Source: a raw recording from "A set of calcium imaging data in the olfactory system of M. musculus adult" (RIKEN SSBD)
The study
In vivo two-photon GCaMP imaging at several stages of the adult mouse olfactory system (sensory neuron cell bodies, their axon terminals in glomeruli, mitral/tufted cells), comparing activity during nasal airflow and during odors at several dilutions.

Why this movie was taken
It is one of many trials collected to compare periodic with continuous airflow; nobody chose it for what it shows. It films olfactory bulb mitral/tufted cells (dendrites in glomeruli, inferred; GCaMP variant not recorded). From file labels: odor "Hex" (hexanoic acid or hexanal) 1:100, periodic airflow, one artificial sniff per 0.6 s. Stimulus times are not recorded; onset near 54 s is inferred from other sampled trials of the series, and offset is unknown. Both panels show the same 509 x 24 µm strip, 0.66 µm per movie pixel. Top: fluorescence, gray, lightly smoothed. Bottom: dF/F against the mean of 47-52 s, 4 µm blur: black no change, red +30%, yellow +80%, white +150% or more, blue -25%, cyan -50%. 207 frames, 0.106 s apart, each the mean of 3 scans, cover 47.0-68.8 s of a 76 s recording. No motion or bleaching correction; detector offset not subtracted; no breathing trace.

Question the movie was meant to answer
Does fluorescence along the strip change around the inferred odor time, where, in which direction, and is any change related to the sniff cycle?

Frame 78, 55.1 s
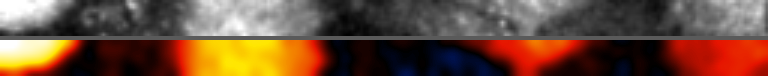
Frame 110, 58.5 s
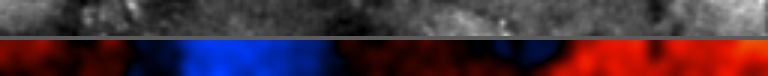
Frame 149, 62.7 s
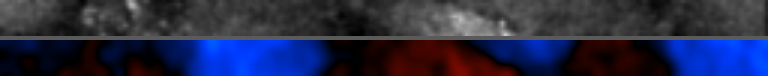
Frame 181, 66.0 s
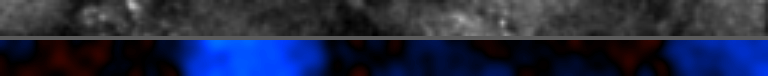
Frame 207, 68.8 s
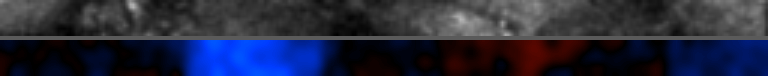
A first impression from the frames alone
The glomerular territory that answers odor first becomes the longest-suppressed, and nearly loses its airflow rhythm. Seen: mitral/tufted dendrites here lead the response (54.5 s, nearly +80%), cross baseline at about 56.2-56.6 s and stay below it to the end, near -23 to -25%, with the pre-odor swing of about 8% almost gone. From the notes' comparison with other trials: under continuous airflow the same patch keeps following Hex pulses at about +35% and falls below baseline only when they stop, in two trials of each type. Odor identity alone therefore does not set the suppression; airflow delivery does. Inference: periodic air may recruit more receptor adaptation, presynaptic GABA-B inhibition of sensory axons or glomerular inhibition. In other work suppressed mitral/tufted calcium mostly follows reduced glutamate input (PMC8059884), which favours loss of drive.

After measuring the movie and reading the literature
Odor briefly excites a glomerulus, then quiets its airflow rhythm
In one mouse's smell center, one of five odor-driven patches fell silent while the odor was still arriving if air came in sniffs but followed every odor pulse if air flowed steadily, and afterwards it sank to about the same low level either way, keeping under a quarter of its sniff rhythm while its neighbors kept or regained theirs.

What could not be tested comes first: no blank, dilution or sensory-axon recordings were available, trial order is confounded with airflow mode, and the cause is therefore open.

One patch of mitral/tufted dendrites, about 75 µm wide, answers Hex strongly and then goes quiet in a way that depends on how air moves through the nose. With sniff-like air it peaks near +75%, falls below rest about 1.7 s after response onset while other patches are still driven, and stays there to the end of the clip in 2 of 2 trials. With continuous air it follows each 0.6 s odor pulse at about +35% and drops for good only when pulses stop, in 2 of 2 trials, although single troughs touch baseline earlier. Its lead over the right patch is less than a frame.

The interpretation needs correcting. Rhythmic air raises this patch's resting fluorescence by about 13%, and in absolute fluorescence all four trials end at nearly the same level, for any plausible display offset. Airflow delivery shapes what happens during the odor but not the depth of suppression afterwards.

The patch also loses most of its odorless sniff rhythm, from about 9% to 1-2%. This happens in 1 of 5 odor-driven patches. All ten blocks of the patch show it; outside, only two blocks at its edge do. The right patch loses half its swing and recovers, and the mid patch never changes.

I favor loss of feedforward drive, probably receptor adaptation reached sooner with sniffs (inferred, about 0.45). Higher first peaks go with less rhythm early after odor, and published work supports the ingredients: suppressed M/T calcium accompanies reduced glutamate, odor adapts sensory input, odorless flow drives M/T rhythm, fast sniffing resembles higher concentration. Several measurements speak against a simple version. The left patch has the largest peak and another patch is driven for six seconds, yet both keep their small rhythms; total drive does not predict loss. Inhibition between glomeruli remains a serious rival (about 0.3), and the bulb itself can adapt. Rhythm also follows fluorescence level, so indicator nonlinearity may exaggerate the loss; at nearly equal level the right patch still swings more than this one.

Motion, bleaching and globally weaker odor are excluded as causes. The likely source paper, Iwata et al. 2017, could not be read. Nearest opened work is PMC8059884. What may be new is narrow: one glomerulus-sized patch in one animal whose airflow response stays reduced for at least eight seconds after its odor. Imaging its sensory axons during clean sniffs before and after odor would decide.

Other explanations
1. Inhibition inside the bulb (between glomeruli, or GABA-B on sensory axons). For: patch-specific; V loses half its rhythm during odor with little sustained response. Against: A stays silent 8 s after odor, when R and R2 are no longer excited. About 0.3, possibly combined with adaptation.
2. Indicator nonlinearity: at lower calcium the same input gives a smaller swing. For: rhythm follows fluorescence level across blocks (rho 0.72-0.76) and R's rhythm grows back with its level. Against: at nearly equal level (0.41) R shows 4.4-4.8% and A 2.4-3.2%. May exaggerate the rhythm loss; cannot by itself make the drop in level. About 0.2 as a main cause of the rhythm loss only.
3. Less odor under periodic air. R reaches equal absolute peaks and R2 pulses twice as strongly with sniffs. Under 0.05 as a global effect.
4. Trial order: files 21-22 (continuous) precede 23-24 (periodic). Not separable here, but A's first peak is as high in 23-24 (0.93, 0.90) as in 21-22 (0.89, 0.85). About 0.1.
5. Denominator effect: shown for most of the mode difference after odor; cannot explain opposite signs at 57-60 s.
6. Motion, focus, bleaching: shift at most 0.4 µm, a 2 µm test shift recovered; cell-body and dark regions within about 3-4%. Under 0.02.
7. Hyperpolarization after excitation or slow calcium extrusion: may add to the floor after odor; does not explain the difference between modes during odor. About 0.1.

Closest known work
Nearest, PMC8059884 (opened in passages): glutamate and calcium imaging on M/T dendrites during repeated inhalation; adapting and suppressive responses, more adaptation at higher concentration, suppression tracking glutamate below baseline. Same response type. Left as new: the same patch under periodic and continuous air, and the fate of its odorless airflow rhythm after odor; neither appears in the passages read.
PMC4585128 (opened): 30 s odor depresses later M/T glomerular responses for minutes, attributed to sensory-neuron adaptation; tests odor and nerve shock, not airflow.
PMC8474650 (opened): bulb output adapts more than input; supports rival 1.
PMC3027679 (opened): odorless pulsed flow imposes rhythm on M/T cells, continuous flow does not; no post-odor loss in the passages read.
PMC6306510 (opened): fast sniffing mimics higher concentration.
PMC7378796 (opened): sniff-locking of sensory and M/T cells; cites Iwata 2017.
PMC6597857, PMC8578712 (abstract openings only): inhalation-linked M/T dynamics.

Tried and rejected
Motion and bleaching as causes. Duplicate frames: none. Globally weaker odor in periodic air: contradicted by R and R2. Deeper suppression after odor under periodic air: rejected in absolute fluorescence for three display offsets. Strong odor drive as a general rule for rhythm loss: rejected, since L and R2 keep theirs. Searches for mechanosensitivity and sniff-rate filtering gave no direct match.

Processing: each frame averages 3 scans (0.106 s), which slightly lowers a 0.6 s rhythm but equally before and after odor. The 4 µm blur is far smaller than the 75 µm patch. The dF/F baseline does create the apparent mode difference after odor. The excerpt ends at 68.8 s of 76 s, so recovery may be missed. The 24 µm strip shows only part of each glomerulus, so patch identity is inferred.

